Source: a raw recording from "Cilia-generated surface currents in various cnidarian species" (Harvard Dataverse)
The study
The authors filmed live cnidarians of many groups, including corals, anemones, hydrozoans and scyphozoans, after adding fluorescent beads to trace any water movement along the body surface. There are usually three specimens or colonies per species, with no recorded treatments or controls.

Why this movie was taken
It is one recording in that cross-species survey. The animal is a live scyphozoan, probably the small polyp stage (inferred). A concentrated suspension of 1-5 µm beads was applied at an unrecorded time. It is a single-panel, magnified colour video under red fluorescence lighting. Beads are bright dots, clumps or clouds, and discs when out of focus; cilia are not labelled, no tissue stain is recorded, and orange-red tints depend on lighting. Other objects may be substrate, dish or tools; orientation is unknown, and the round black border is the edge of the optics. The excerpt covers 0.0 to 20.0 s of a 44 s video and overlaps the part the authors tracked: 300 frames, 0.0667 s apart, every second frame kept, shrunk 2.25x and cropped. Scale is about 1.1 µm/pixel (inferred). Beads can also move by sinking, leftover flow or animal movement, and can stick in mucus; whole-view shifts and focus or brightness changes can come from the camera or operator.

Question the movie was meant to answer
Do beads move along this animal's surface, and if so, where, in what direction and how fast?

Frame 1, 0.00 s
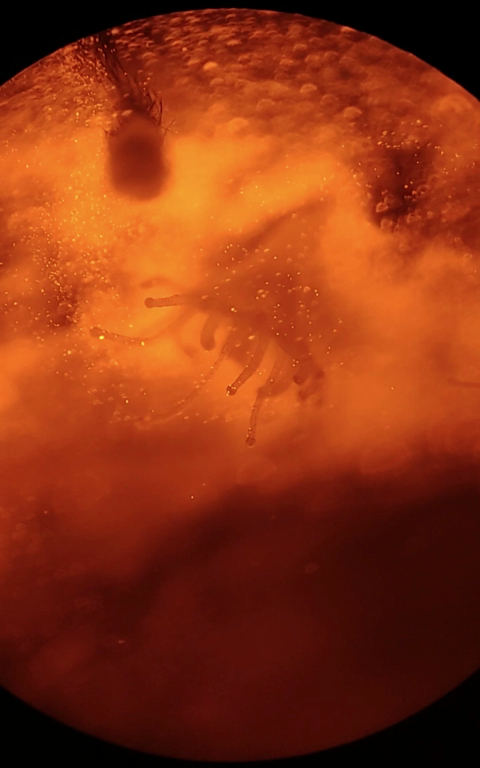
The animal is probably a *Sanderia malayensis* scyphistoma, the polyp stage: a soft cup-shaped calyx ringed by slender tentacles around a mouth, normally anchored by a stalk. Two epithelia separated by jelly-like mesoglea build its body. In scyphozoan polyps generally, epitheliomuscular cells shorten and bend the tentacles, nematocytes capture prey, and outer epithelial cells bear cilia that can move water and mucus across the surface. Such currents could bring particles to the tentacles, clear debris or renew oxygen at the skin. The beads test whether this animal drives one, since the cilia themselves are unlabelled.

The polyp is at least partly expanded: several tentacles reach out from the shadowed calyx, some straight and others curved, so its muscles are not in full contraction. The tentacles end in small knobs, probably rich in nematocytes. Beads lie over the calyx and tentacles, and many more crowd the area beyond the tentacle tips; a few bright ones coincide with tentacles and may be stuck there or merely lie in line with them. The blunt, bristly body nearby is unidentified and could be a tool, debris or another organism. One frame cannot show whether beads are drifting, sinking or carried by cilia; coherent motion relative to the tissue would be the telling evidence.

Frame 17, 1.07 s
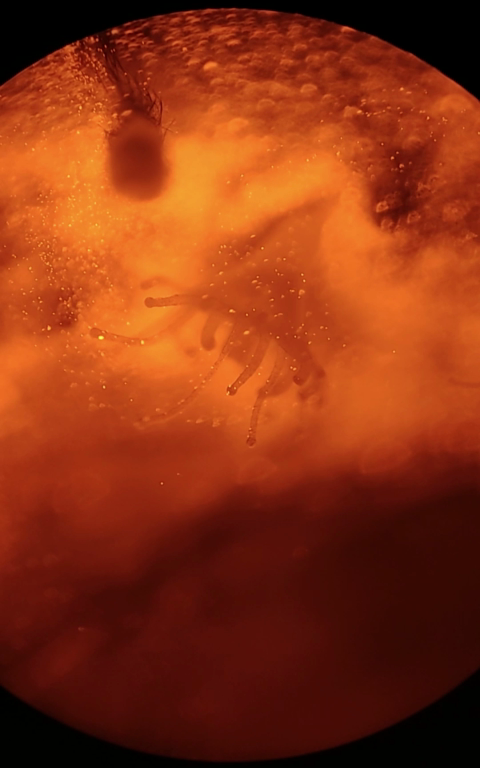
The polyp holds its tentacles steady while the water around it moves, so muscle contraction is not driving this drift. Tentacle tips and calyx stay put, yet isolated beads in open water beyond the tentacles travel steadily sideways past the crown, at roughly 30-45 µm/s if the inferred scale holds. A bead on the far side of the calyx keeps a similar speed of about 35 µm/s, but its heading differs from theirs by more than 60 degrees, while the background stays still. This is neither a whole-view shift nor one uniform stream; the water turns around the animal.

Beads over the upper calyx already share a path. Most cross it toward the long tentacle's side at about 12 µm/s, less than half the open-water speed. Leftover flow slowed by drag near tissue would look like this, and so could a current driven by cilia on the epidermis, because bead depth is unknown. The bright beads at and behind one tentacle's knob do not move with the water, so they are probably stuck, perhaps in mucus.

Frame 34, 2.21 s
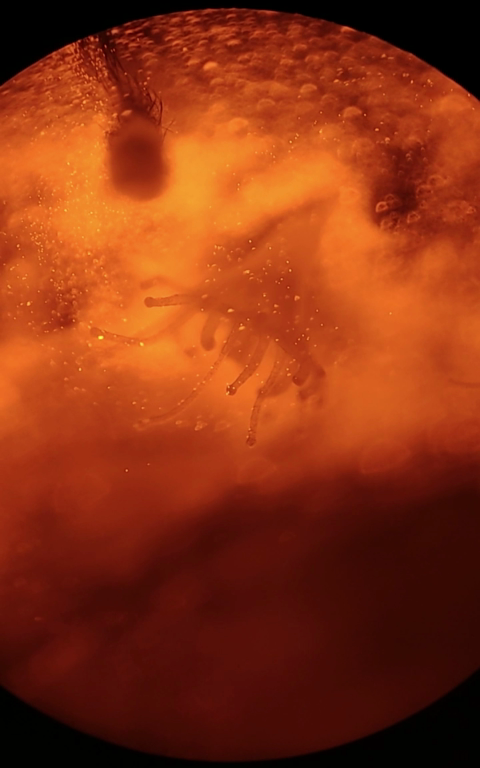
The polyp still holds its tentacles and calyx in the same posture, so the water and beads around it are moving without visible help from its muscles. In open water beyond the tentacle tips, two beads keep travelling sideways at roughly 30-36 µm/s on the inferred scale. On the opposite side of the calyx the water runs at a steep angle to them, so the flow bends around the animal.

Over the upper calyx, most beads still cross toward the long tentacle's side at about 12 µm/s, while a larger bead over the lower calyx creeps toward the tentacle bases at only about 5-10 µm/s. On the flank farthest from the long tentacle, beads go opposite ways within a small area, some moving up the outer side and others down the inner side. That is how a small eddy would look. Cilia beating on the epidermis can roll water into such eddies; in corals, ciliary vortices form at the tissue surface [PMC7200650]. Residual flow curling past the body could also do it. The bright beads on one tentacle stay nearly fixed, supporting adhesion, probably in mucus, rather than ciliary transport there.

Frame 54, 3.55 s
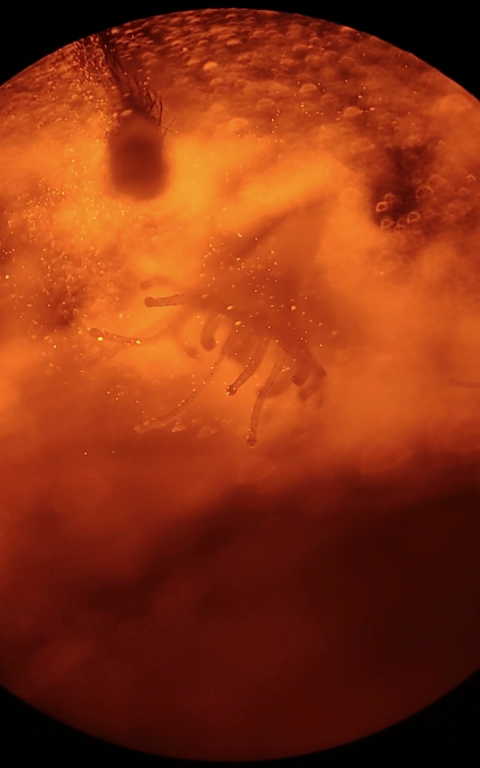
The polyp keeps its posture, so the continuing bead movement still needs no muscle contraction. The two open-water beads beyond the tentacle tips hold their course at roughly 30-36 µm/s on the inferred scale. Elsewhere the water is calming: beyond the calyx's far flank, on the side away from the tentacles, fewer beads move fast and those that do have slowed from about 34 to 27 µm/s since the start. Leftover flow therefore makes up at least part of this motion.

Over the upper calyx, beads still share a path toward the long tentacle's side at about 11 µm/s, while the larger bead keeps creeping toward the tentacle bases at about 10 µm/s. At the far flank, beads still curl around a small eddy. One uniform stream cannot explain these paths. Recirculation around the body, different depths, sinking of the larger bead or a ciliary current over the epidermis could each contribute.

The bright bead at the long tentacle's knob remains fixed, supporting adhesion. The one behind it has begun to creep, about 4 µm across the tentacle and slightly tipward, so its hold is looser. Surface transport by cilia is possible but not shown.

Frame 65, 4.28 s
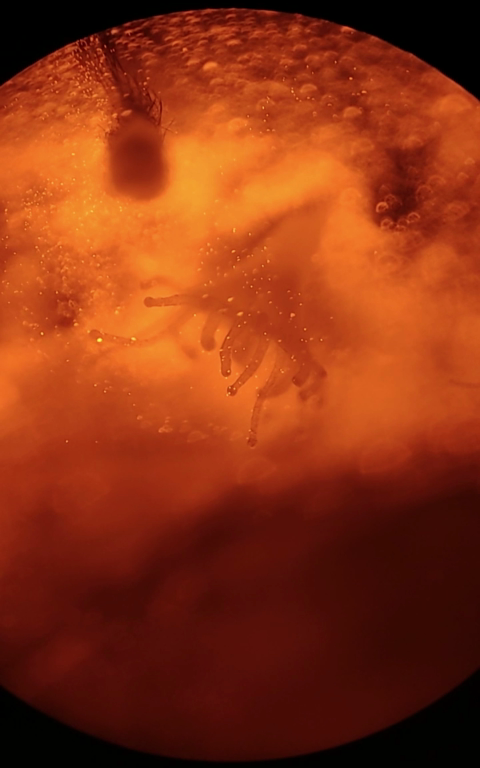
One tentacle abruptly contracts while its neighbours stay extended, the first clear muscle action in this movie. The long, thin tentacle, curved away from the crown, becomes a short, thicker, steeper one between about 3.6 and 3.9 s, losing roughly two thirds of its length (about 100 µm on the inferred scale), then stays short. Its fixed base and thickening indicate active shortening, probably by longitudinal epitheliomuscular cells, with tissue volume conserved. In the moon jellyfish polyp these ciliated skin cells carry the tentacle's longitudinal muscle, and tentacles retract independently of each other [PMC4524682].

Bead contact could have triggered this withdrawal, but it could be spontaneous; no capture is visible.

The twitch also moves the water. Two beads by the shortening tentacle's base jump about 6-7 µm away from the tentacle row within about 0.2 s and do not spring back, and a bead farther over the calyx shifts about 4 µm. The loose bead behind the long tentacle's knob also creeps faster around this time. The larger bead over the calyx keeps moving toward the tentacle bases at about 11 µm/s with no clear jump, so the pulse fades with distance. Muscle thus stirs the water locally, on top of a flow that was already running.

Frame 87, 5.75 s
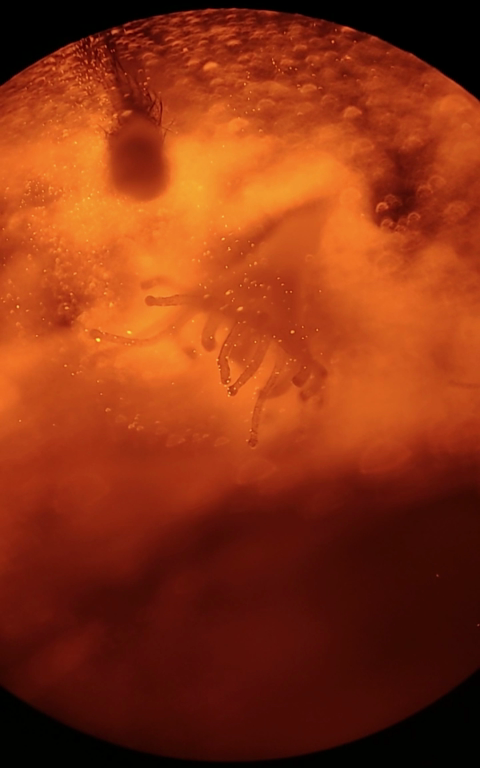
The polyp keeps its posture, and the contracted tentacle has begun to recover. Its tip slides about 10 µm back outward on the inferred scale, only about a tenth of what it lost, so the withdrawal far outlasts the twitch. Its neighbours remain extended, consistent with a local response.

On the long, straight-tipped tentacle, the bead behind the knob creeps across the tentacle and slightly tipward, about 8 µm (roughly 5-6 µm/s), while the bead at the knob and the tentacle itself barely move. A loose hold in mucus, cilia beating beneath it, or slow water just above the skin could explain this; one bead cannot decide.

Around the main tentacle row, moving beads now share a heading close to the tentacles' own axis. They drift tipward at about 6 µm/s, and none tracked on or between these tentacles goes back toward the bases. Over the upper calyx, beads still cross toward the long tentacle's side at about 10 µm/s, and at the far flank they circle more slowly than before. Tipward movement along the tentacles is what surface cilia could produce, but water drifting outward between the tentacles would carry beads the same way.

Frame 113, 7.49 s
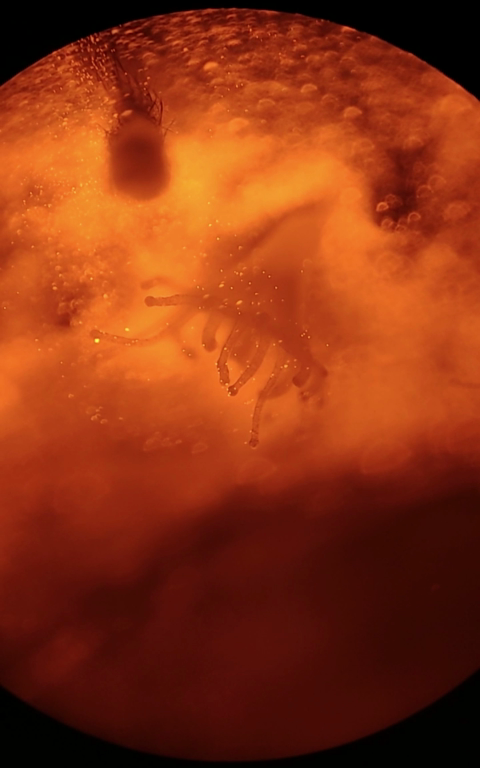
The polyp holds its posture, and the contracted tentacle remains short about 3.7 s after its twitch, its slight recovery having stalled. Longitudinal muscle shortens quickly, while re-extension is slower. Moon jellyfish polyp tentacles are solid, with a core of large vacuolated cells and circular fibres beneath the longitudinal muscle [PMC4524682]; if these are alike, elastic recoil of that core and squeezing by the circular fibres probably restore length.

On the long, straight-tipped tentacle, the loose bead behind the knob moves on by only about 4 µm, roughly 2 µm/s on the inferred scale. The bead at the knob and the tentacle barely move. A mucus hold or a change of height above the skin could slow the bead, though intermittent cilia cannot be excluded.

Beyond the tentacle tips, a loose group of out-of-focus beads drifts sideways at about 20-25 µm/s, at a depth away from the sharp tentacles, so bulk flow is the simplest carrier there. Around the tentacle row, beads keep drifting tipward at about 4 µm/s. Over the upper calyx they move at about 8 µm/s, still toward the long tentacle's side and now bending toward the tentacles. The polyp thus sits in an ordered flow that runs over the calyx and out along the tentacles.

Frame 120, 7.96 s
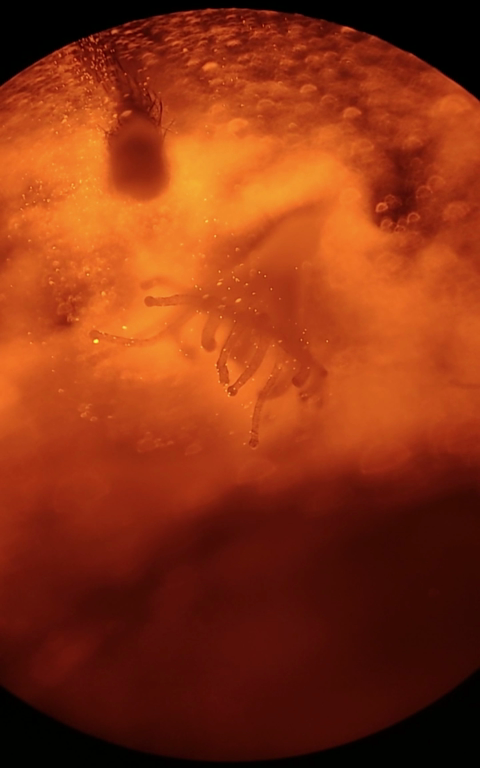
The polyp keeps its posture and its withdrawn tentacle stays short, so no new muscle action drives the water over this half second.

Beyond the tentacle tips, the out-of-focus beads keep moving sideways toward the free end of the long tentacle, but not as one sheet. The group nearer that tentacle's tip advances about 12 µm, roughly 25 µm/s on the inferred scale, while beads below the crown move more slowly. This speed gradient fits sheared or recirculating flow, perhaps at several depths. A ciliary current could add to it, but the frames cannot separate the two.

On the long tentacle, the loose bead shifts only about 2-4 µm, across and slightly tipward, while the knob bead hardly moves. This is close to the measurement limit. Beads over the upper calyx keep their common heading, toward the long tentacle's side and bending toward the tentacles, at about 9 µm/s, and those in the tentacle row drift tipward at about 5 µm/s. The flow over the animal is therefore steady in direction, though the frames do not show whether the skin or the surrounding water drives it.

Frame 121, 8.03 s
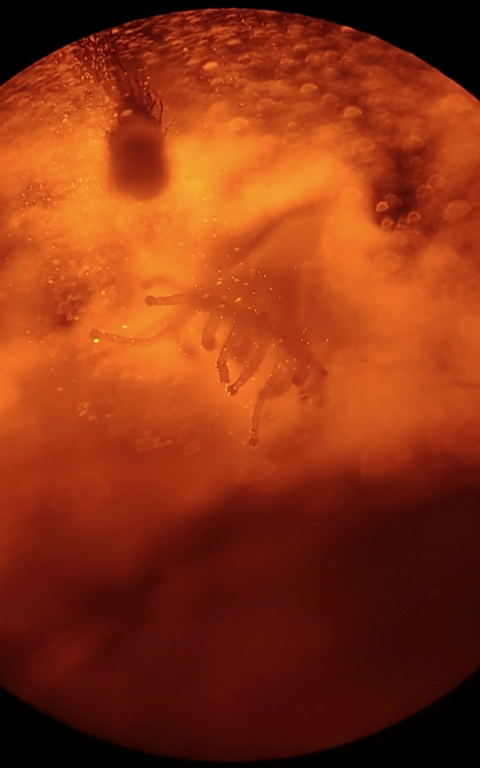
The polyp shows no new behaviour over this 0.07 s. Its calyx and extended tentacles keep their posture, and the withdrawn tentacle stays short, so its longitudinal muscle neither contracts further nor visibly re-extends the tentacle.

The beads over the calyx and near the tentacle bases keep almost the same arrangement, with shifts of only about 1 µm on the inferred scale. Background structures away from the animal shift by a similar amount, so these steps cannot be assigned to cilia on the epidermis. Even the 25 µm/s open-water drift seen earlier would carry a bead less than 2 µm in this time, so the stillness does not mean the water has stopped. It only excludes a sudden twitch or a rapid sweep of beads across the calyx. Slow ciliary transport, adhesion in mucus and sluggish water near the skin all remain possible.

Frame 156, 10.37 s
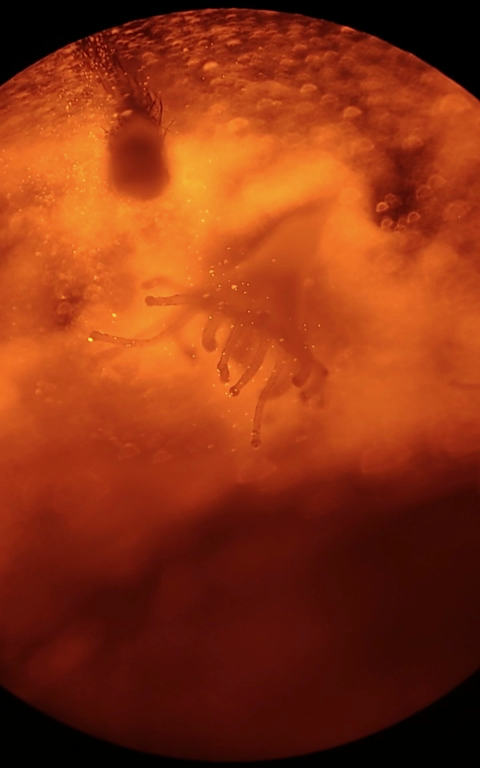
The polyp holds its posture and the withdrawn tentacle stays short, while beads over the calyx go on sharing a direction. Several drift away from the main row of tentacles, one bright bead near the calyx edge covering about 15-19 µm at a fairly steady 6-8 µm/s, and others sweep across toward the long tentacle's side and turn down into the tentacle row. There, beads continue tipward at about 4 µm/s. Ciliary beating along the epidermis could produce this. However, the bead beside the long tentacle moves away from that tentacle's flank at a similar 7-8 µm/s, although it is no longer on skin, so slow water passing both structures explains the motion equally well.

That bead's steady departure argues against a tightening mucus tether. The knob bead is not firmly fixed either: it slides about 7 µm around the knob toward the tip while the tentacle barely moves, suggesting loose mucus or water flow close to the skin.

Beyond the tentacles, out-of-focus bead groups still travel faster, roughly 12-25 µm/s, on curving paths, slower than earlier in the movie. The broad flow is decaying, whereas the tipward drift at the tentacles is not clearly weaker.

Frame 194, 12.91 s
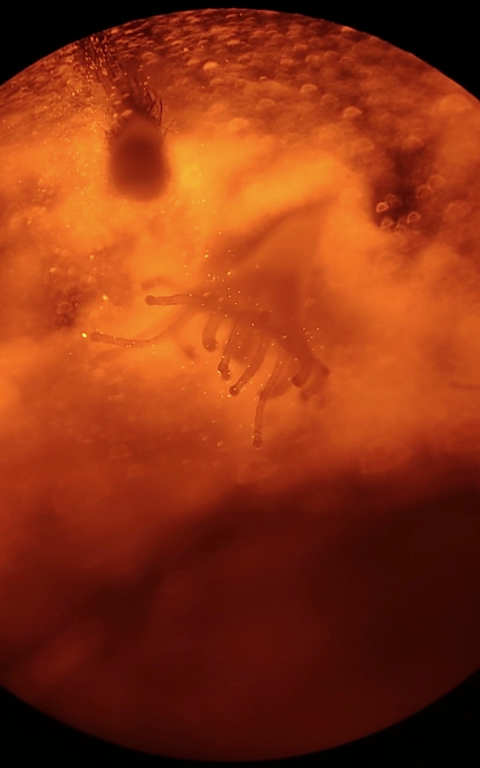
Two tentacles of the polyp are now losing beads at their tips. The bead at the long tentacle's knob separates, leaving a visible gap. It moves steadily about 8-9 µm tipward and slightly sideways (3-4 µm/s on the inferred scale) while the knob stays put, so any mucus hold is weak or has stretched into an unseen strand. On a neighbour in the main row, beads that sat on the knob gather at its end and then lie just beyond it, displaced along that tentacle's own axis.

Tentacle cilia could be clearing both; moon jellyfish polyp tentacles are ciliated all over their skin cells [PMC4524682], and in black corals ciliary flow runs from the mouth area out toward the tentacles [PMC13319206]. But water between the row's tentacles drifts in the same tipward direction at about 4 µm/s, and the bead beside the long tentacle, already off the skin, moves at about 9 µm/s partly in its neighbour's direction. Slow water dragged near each surface explains the losses too.

Several beads over the upper calyx continue away from the main tentacle row, roughly 5-8 µm/s, while those at the opposite flank still circle in the small eddy. No tentacle clearly twitches, so muscle is not driving these drifts.

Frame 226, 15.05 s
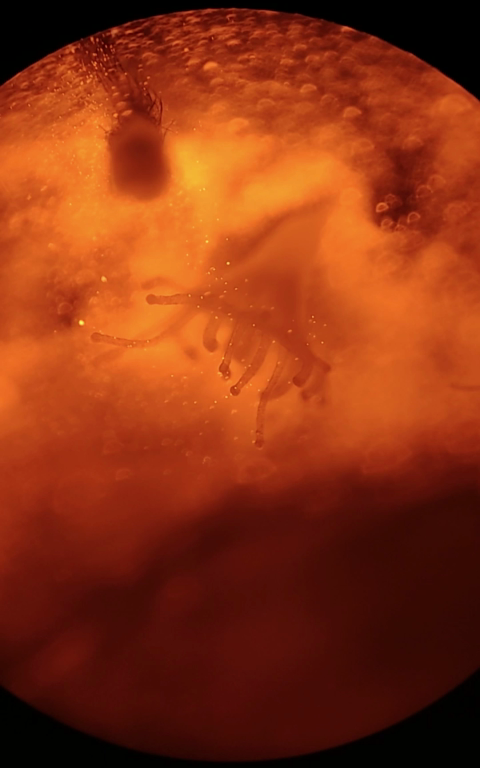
The bead shed from the long tentacle's knob now moves with the surrounding water. It turns from tipward to nearly straight across the tentacle's line and speeds up, from 3-4 µm/s before to about 6 and then 8 µm/s on the inferred scale, while the tentacle barely moves. Its path now runs almost parallel to that of the bead farther off the flank, which moves at about 9-10 µm/s. Gaining speed with distance is what slow flow would do as drag from the skin fades. Any mucus strand would have to be very slack, and cilia may still have helped the bead detach.

The beads shed by the neighbouring tentacle leave on a different heading, outward along that tentacle's own axis, like the water around it. The drift is therefore not one broad stream: it runs out along the tentacle row, then turns up past the long tentacle's tip. Such a curved pattern could be residual circulation or a current that the polyp's cilia keep going. Beads over the upper calyx are now fewer and slower, mostly about 3-7 µm/s. The withdrawn tentacle stays short, its shaft thinning behind a distinct dark knob, and no new contraction is evident.

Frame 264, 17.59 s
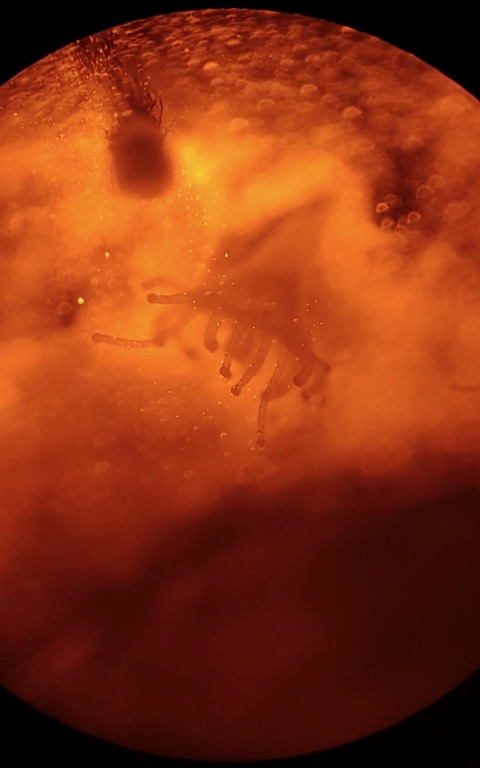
A second tentacle on the polyp contracts. Between about 16.1 and 16.3 s, a faint, out-of-focus tentacle running behind the sharp, long one pulls back from a smooth outward curve to a thicker stub nearer the crown, its tip retreating about 70 µm on the inferred scale. The sharp tentacle and its neighbours keep their posture, so this was probably another local shortening of longitudinal epitheliomuscular cells. No trigger is visible.

The bead shed from the long tentacle's knob shows no jump at that moment. It goes on moving away from the tentacle, speeding up from roughly 8 to 12 µm/s, and now about matches the bead farther off the flank, which moves at about 11 µm/s. A bright bead over the calyx edge shares their heading at only about 4 µm/s, while another just beyond the calyx moves at about 8 µm/s. This gradient fits drift braked near tissue. At fixed places the open flow has fallen to about half its starting speed, but the drift along the tentacle row (about 3-4 µm/s) and the small flank eddy (about 6 µm/s) hold nearly steady. A purely leftover flow should fade everywhere, so something may be sustaining the flow near the polyp, cilia being one candidate and warming by the lamp another.

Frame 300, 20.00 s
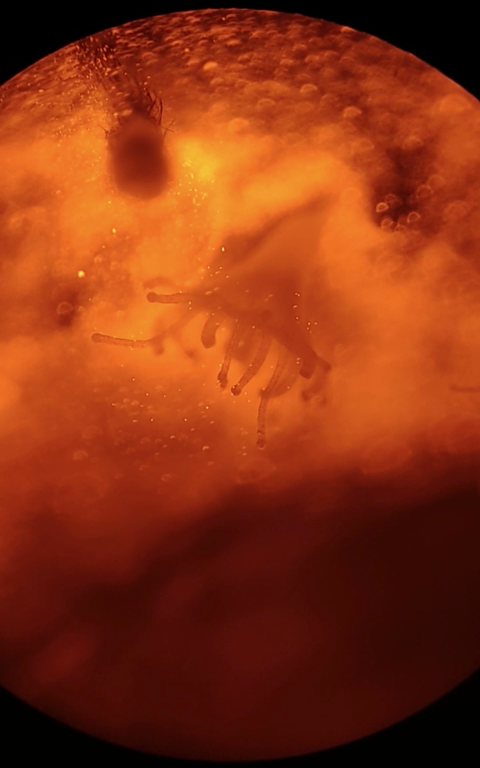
Two more tentacles shorten while another recovers. At about 18.3-18.4 s the short, curved tentacle beside the row pulls its tip back about 8 µm on the inferred scale, then eases slightly. At about 19.3-19.5 s a short one on the crown's opposite side draws its knob roughly 13 µm toward its base. Their neighbours hold their posture, so these are probably local pulls by longitudinal epitheliomuscular cells, though a bend or tilt remains possible and no trigger is visible. From about 18.5 s the first tentacle to withdraw re-extends slowly by about 10 µm, still far short of its original length. Quick shortening and slow recovery fit muscle working against elastic tissue.

The bead shed from the long tentacle's knob has stopped speeding up, travelling away from the tentacle at a steady 12 µm/s; the bead farther off the flank moves at about 11 µm/s. This plateau fits a bead that has left the slow water near the skin and joined the background drift. A bright bead at the calyx edge still moves only about 3 µm/s.

Beads therefore do move near this polyp, fastest clear of its surface. The small eddy beside the calyx and the tipward drift along the row persist to the end, so cilia may help sustain them, but this is not proven.

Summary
The animal is probably a *Sanderia malayensis* polyp. Its muscles move individual tentacles, while an ordered, slowly weakening flow carries the beads around it. Its calyx stayed expanded throughout. One long tentacle lost about two thirds of its length at 3.6-3.9 s, regained about 10 µm by 5.7 s and about 10 µm again after 18.5 s. A second contracted at 16.1-16.3 s, and two short ones pulled in by about 8 µm at 18.3-18.4 s and 13 µm at 19.3-19.5 s. Longitudinal epitheliomuscular cells probably drove these local pulls, since neighbouring tentacles kept their posture.

From the start, beads over the upper calyx shared a path toward the long tentacle's side (about 12 µm/s on the inferred scale), later bending toward the tentacles and slowing. Moving beads around the main tentacle row drifted tipward at about 4 µm/s, and others circled in a small eddy at the opposite flank. Open-water beads moved fastest, at 30-45 µm/s early on. Two tentacles lost beads at their tips. On the long one, the flank bead was clear by 10.37 s; the knob bead separated by 12.91 s, sped up to about 12 µm/s, then held that speed.

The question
Partly answered. Beads do move over and beside the animal, in an ordered pattern: across the calyx, tipward along the tentacle row at about 4 µm/s, then in a wide curve past the crown. Almost none tracked on or between the row's tentacles went baseward. Whether the skin drives this is not shown. Against it, beads move fastest away from tissue, open flow fell to about half or less over 20 s, and beads over the calyx slowed from about 12 to 4 µm/s. For it, the tipward drift and the flank eddy (about 6 µm/s after 3 s) stayed nearly steady while the wider flow decayed. Specimen 3 of this species also shows a steady stream along its calyx for about 20 s, beside a large swirl. Ciliary vortices are established in corals [PMC7200650] and moon jellyfish polyp tentacles are ciliated [PMC4524682]. Decaying leftover flow with a possible ciliary contribution fits best; lamp-driven convection could also sustain it. Bead depth is unknown, cilia are unlabelled and no bead-only or arrested-cilia control is recorded.

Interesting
1. Single tentacles contract while the calyx and neighbours stay extended (clear at 3.6-3.9 s and 16.1-16.3 s, smaller at 18.3 and 19.3 s). This suggests local neuromuscular control, triggered by bead contact or spontaneous. The first twitch also flung nearby beads 6-7 µm, so muscle mixes water near the crown. Confidence is high for the events and low for the trigger. Compare twitch rates with and without beads, and after touching one tentacle.

2. Two tentacles pointing in different directions both shed beads at their tips, and beads on the row creep tipward. Cilia could be clearing the tentacles, or water moving outward between them could strip weakly held beads. The loss is clear; the mechanism is uncertain. Stain mucus, image cilia at high speed, and repeat with cilia reversibly arrested.

3. Near-tissue flow holds while the wider flow fades. A sustained source near the polyp, such as cilia, or convection could explain this. Confidence is moderate for the pattern and low for the cause. Record for minutes after the water settles, with a dead or absent polyp as control. The fall in beads over the calyx, to about a third by 20.00 s, fits the same flow carrying them off, though loss of focus may add to it.

